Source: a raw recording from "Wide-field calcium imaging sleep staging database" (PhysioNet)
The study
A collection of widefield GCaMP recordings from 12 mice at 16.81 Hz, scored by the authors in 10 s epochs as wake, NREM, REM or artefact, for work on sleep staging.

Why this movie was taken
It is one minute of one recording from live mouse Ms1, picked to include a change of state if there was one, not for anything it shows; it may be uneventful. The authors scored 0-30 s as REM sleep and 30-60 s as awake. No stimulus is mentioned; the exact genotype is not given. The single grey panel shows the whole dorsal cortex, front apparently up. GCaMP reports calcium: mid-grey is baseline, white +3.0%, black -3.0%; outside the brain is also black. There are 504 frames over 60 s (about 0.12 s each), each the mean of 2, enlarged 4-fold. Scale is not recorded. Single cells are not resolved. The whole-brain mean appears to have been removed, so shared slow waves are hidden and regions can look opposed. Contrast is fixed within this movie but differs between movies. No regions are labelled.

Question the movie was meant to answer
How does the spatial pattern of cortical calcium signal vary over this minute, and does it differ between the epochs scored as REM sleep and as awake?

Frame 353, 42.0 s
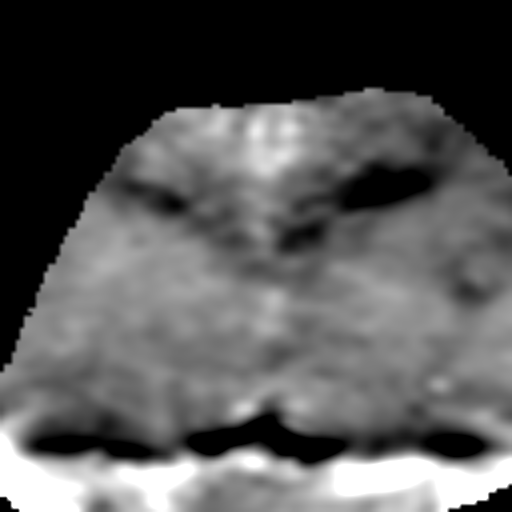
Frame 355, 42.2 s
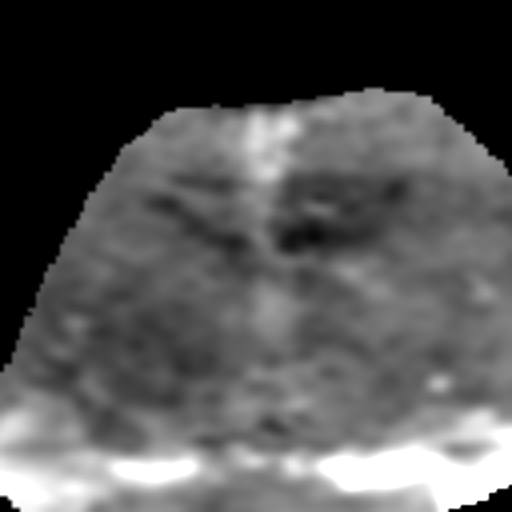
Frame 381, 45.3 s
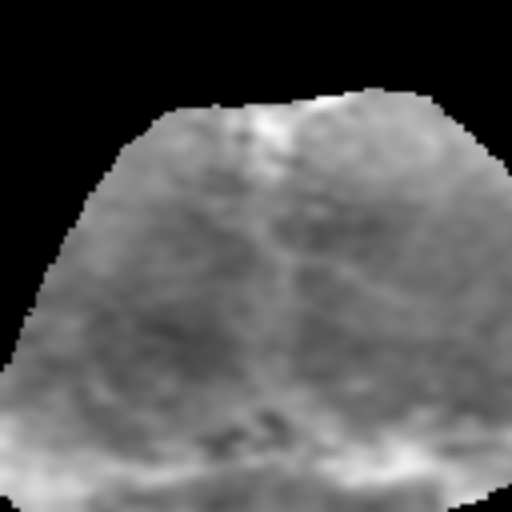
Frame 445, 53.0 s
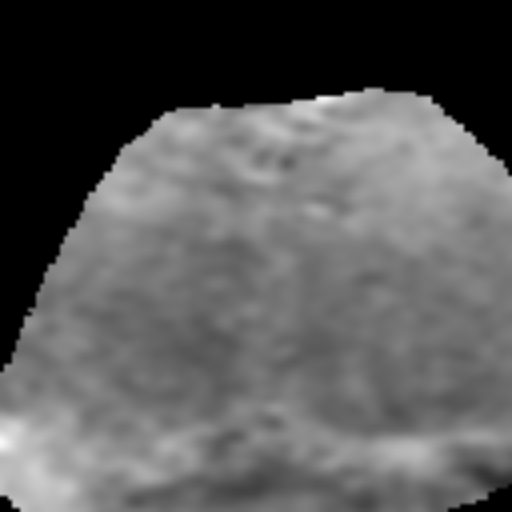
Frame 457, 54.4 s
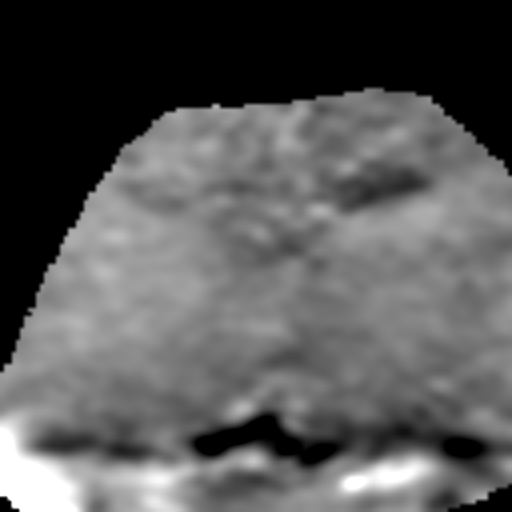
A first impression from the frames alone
Anterior cortex recovers front first after waking, and the bright-dark border moves backward over many seconds. Seen: at 41.0 s only the frontal pole is above baseline while the patch behind it stays low. At 45.3 s the low survives mainly as a band along its rear part. At 47.8 s the bright zone covers much of anterior cortex, and by 58.1-59.9 s its rear border lies near the rear limit of the old patch. The notes describe a slow reversal but not this spatial order. Known: in other mice motor cortex is relatively active in wake and retrosplenial cortex in REM. Inference: frontal areas may regain wake-level drive before motor areas, for example through uneven return of monoaminergic or thalamic input. A slowly settling brain, regional blood-volume recovery or a changing subtracted mean could also move a border this slowly.

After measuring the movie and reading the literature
Front-first brightening after REM: probably movement or blood
In one awakening from REM sleep (1 of 1, one mouse), the calcium-movie signal rose at the very front of the cortex about 8 to 14 seconds before it rose just behind, but the delay disappears when one image component that looks like tissue movement or blood-vessel change is removed.

The decisive tests (reflectance correction, registration of raw frames, EMG, further REM-to-wake changes) cannot be run here, and the nearest substitute came out against a neural front.

In the one REM-to-wake change available (1 of 1, one mouse), anterior cortex goes from below to above the brain-wide mean, front first. Half of the change is reached at about 38 s near the frontal pole and 52-53 s some 32 rows behind, on both sides. The order holds for all baseline and end windows and when burst frames are cut. Averaging two frames cannot make a delay of seconds. Uniform mean subtraction cannot make the front-minus-rear difference, which on the right rises from -0.13 to +1.78% and decays to +0.29%; with parietal cortex as reference the delay is nearer 8 s than 14 s. So the reader's observation stands.

Its meaning does not follow. The frontal step comes within about a second of a movement burst. The patch behind darkens below its REM level on arousal, recovers, darkens again with a second burst at 42 s, and then brightens. Meanwhile the fine texture of the image, stable through most of REM, breaks near 34 s, and vessel-like streaks border the patch. One texture component rises at 33 s and fades by about 46 s. With its contribution removed, using weights fitted only to fast fluctuations, the anterior rise remains but rows 26-50 switch together at 35-38 s. That is close to the reader's own refutation criterion.

The evidence is not all one way. Two other texture components leave the order intact when removed singly, movement templates do not resemble the lasting change, and a real, sharp-edged dark patch could leak into the texture measure. A blend of frontal and rear traces describes the rows between, but so it would for a broad front.

My explanation is a dark transient, from displaced tissue or changing vessels, laid over a more nearly simultaneous anterior rise (inference, about 65%). Vessels constrict within seconds of waking from REM, and activity-independent fluorescence shifts with locomotion. Cause and mechanism are untested. None of four NREM-to-wake changes shows the sweep, and a change within REM at 11.5 s is nearly synchronous across anterior rows.

The nearest known result is front-to-back awakening in human EEG (PMC12459234). The lasting rise itself agrees with motor cortex being more active in wake than in REM (PMC9653484). A slow order inside mouse anterior cortex would be new, but I give it about 10%.

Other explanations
1. Neural front: frontal areas regain wake drive before motor areas. About 12%. For: bilateral, monotonic, survives re-referencing and burst cutting; human awakenings from REM run front to back (PMC12459234). Against: order lost on removing one texture component; 0 of 4 NREM-to-wake changes; n = 1.

2. Regional neural difference without a front: motor patch transiently suppressed at arousal while frontal cortex rises. About 13%. For: two-trace mix and the renewed dip at the second burst. Against: same texture test.

3. Blood-volume recovery alone, no displacement. Included in the best explanation. For: arterioles constrict within seconds on waking from REM (PMC7758068; PMC9941497). Against: the REM blood-volume rise is smaller in anterior regions and reverses promptly on waking (PMC13408869).

4. Changing subtracted mean. About 3%. The order survives, but the reference stretches the last leg from about 46 s to 52 s.

5. Unresolved other causes: about 7%.

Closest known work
PMC12459234 (opened), nearest: human high-density EEG; on awakening from NREM and REM, high-frequency changes appear frontal first and occipital last. Same: front-to-back order on waking from REM. Differs: human EEG power, whole cortex, many events; here calcium level within anterior mouse cortex, one event. Left as new if real: an 8-14 s order inside mouse anterior cortex.

PMC9653484 (opened): mouse cortex-wide calcium imaging, global signal removed; motor cortex more active in wake and suppressed in REM, retrosplenial the reverse. Same: end states. Differs: passages read give state averages and NREM-to-REM, no order on waking.

PMC13408869 (opened): mouse widefield blood volume; REM rise starts in retrosplenial cortex and reaches anterior about 15 s later; prompt return on waking. Same: slow regional delays. Differs: blood volume, REM onset, opposite direction.

PMC7758068 (opened) and PMC9941497 (opened): arteriole constriction on waking from REM; rival, no cortical order in passages read.

PMC12119086 (opened): activity-independent GFP changes at locomotion onset, differing by region, attributed mainly to haemodynamic occlusion.

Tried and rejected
Could not be run: haemodynamic correction, rigid registration, EMG alignment and repeats over many awakenings, because raw fluorescence, reflectance, EMG and a second REM-to-wake movie are absent. Came out against the claim: texture-component correction and four NREM-to-wake changes.

Artefacts rejected as sole cause: repeated or spliced frames; baseline or end window; uniform mean subtraction; burst frames themselves; burst motion template as the lasting map.

Not decisive: the two-trace test; correction with all four texture components, which also shrinks the steps and leaves no usable order (rho 0.23-0.49). Cross-correlation lag in the main movie is 11.9 s on the left, at the search limit, and 8.3 s on the right; long lags in Ms4 and Ms6, also near the limit, were not used.

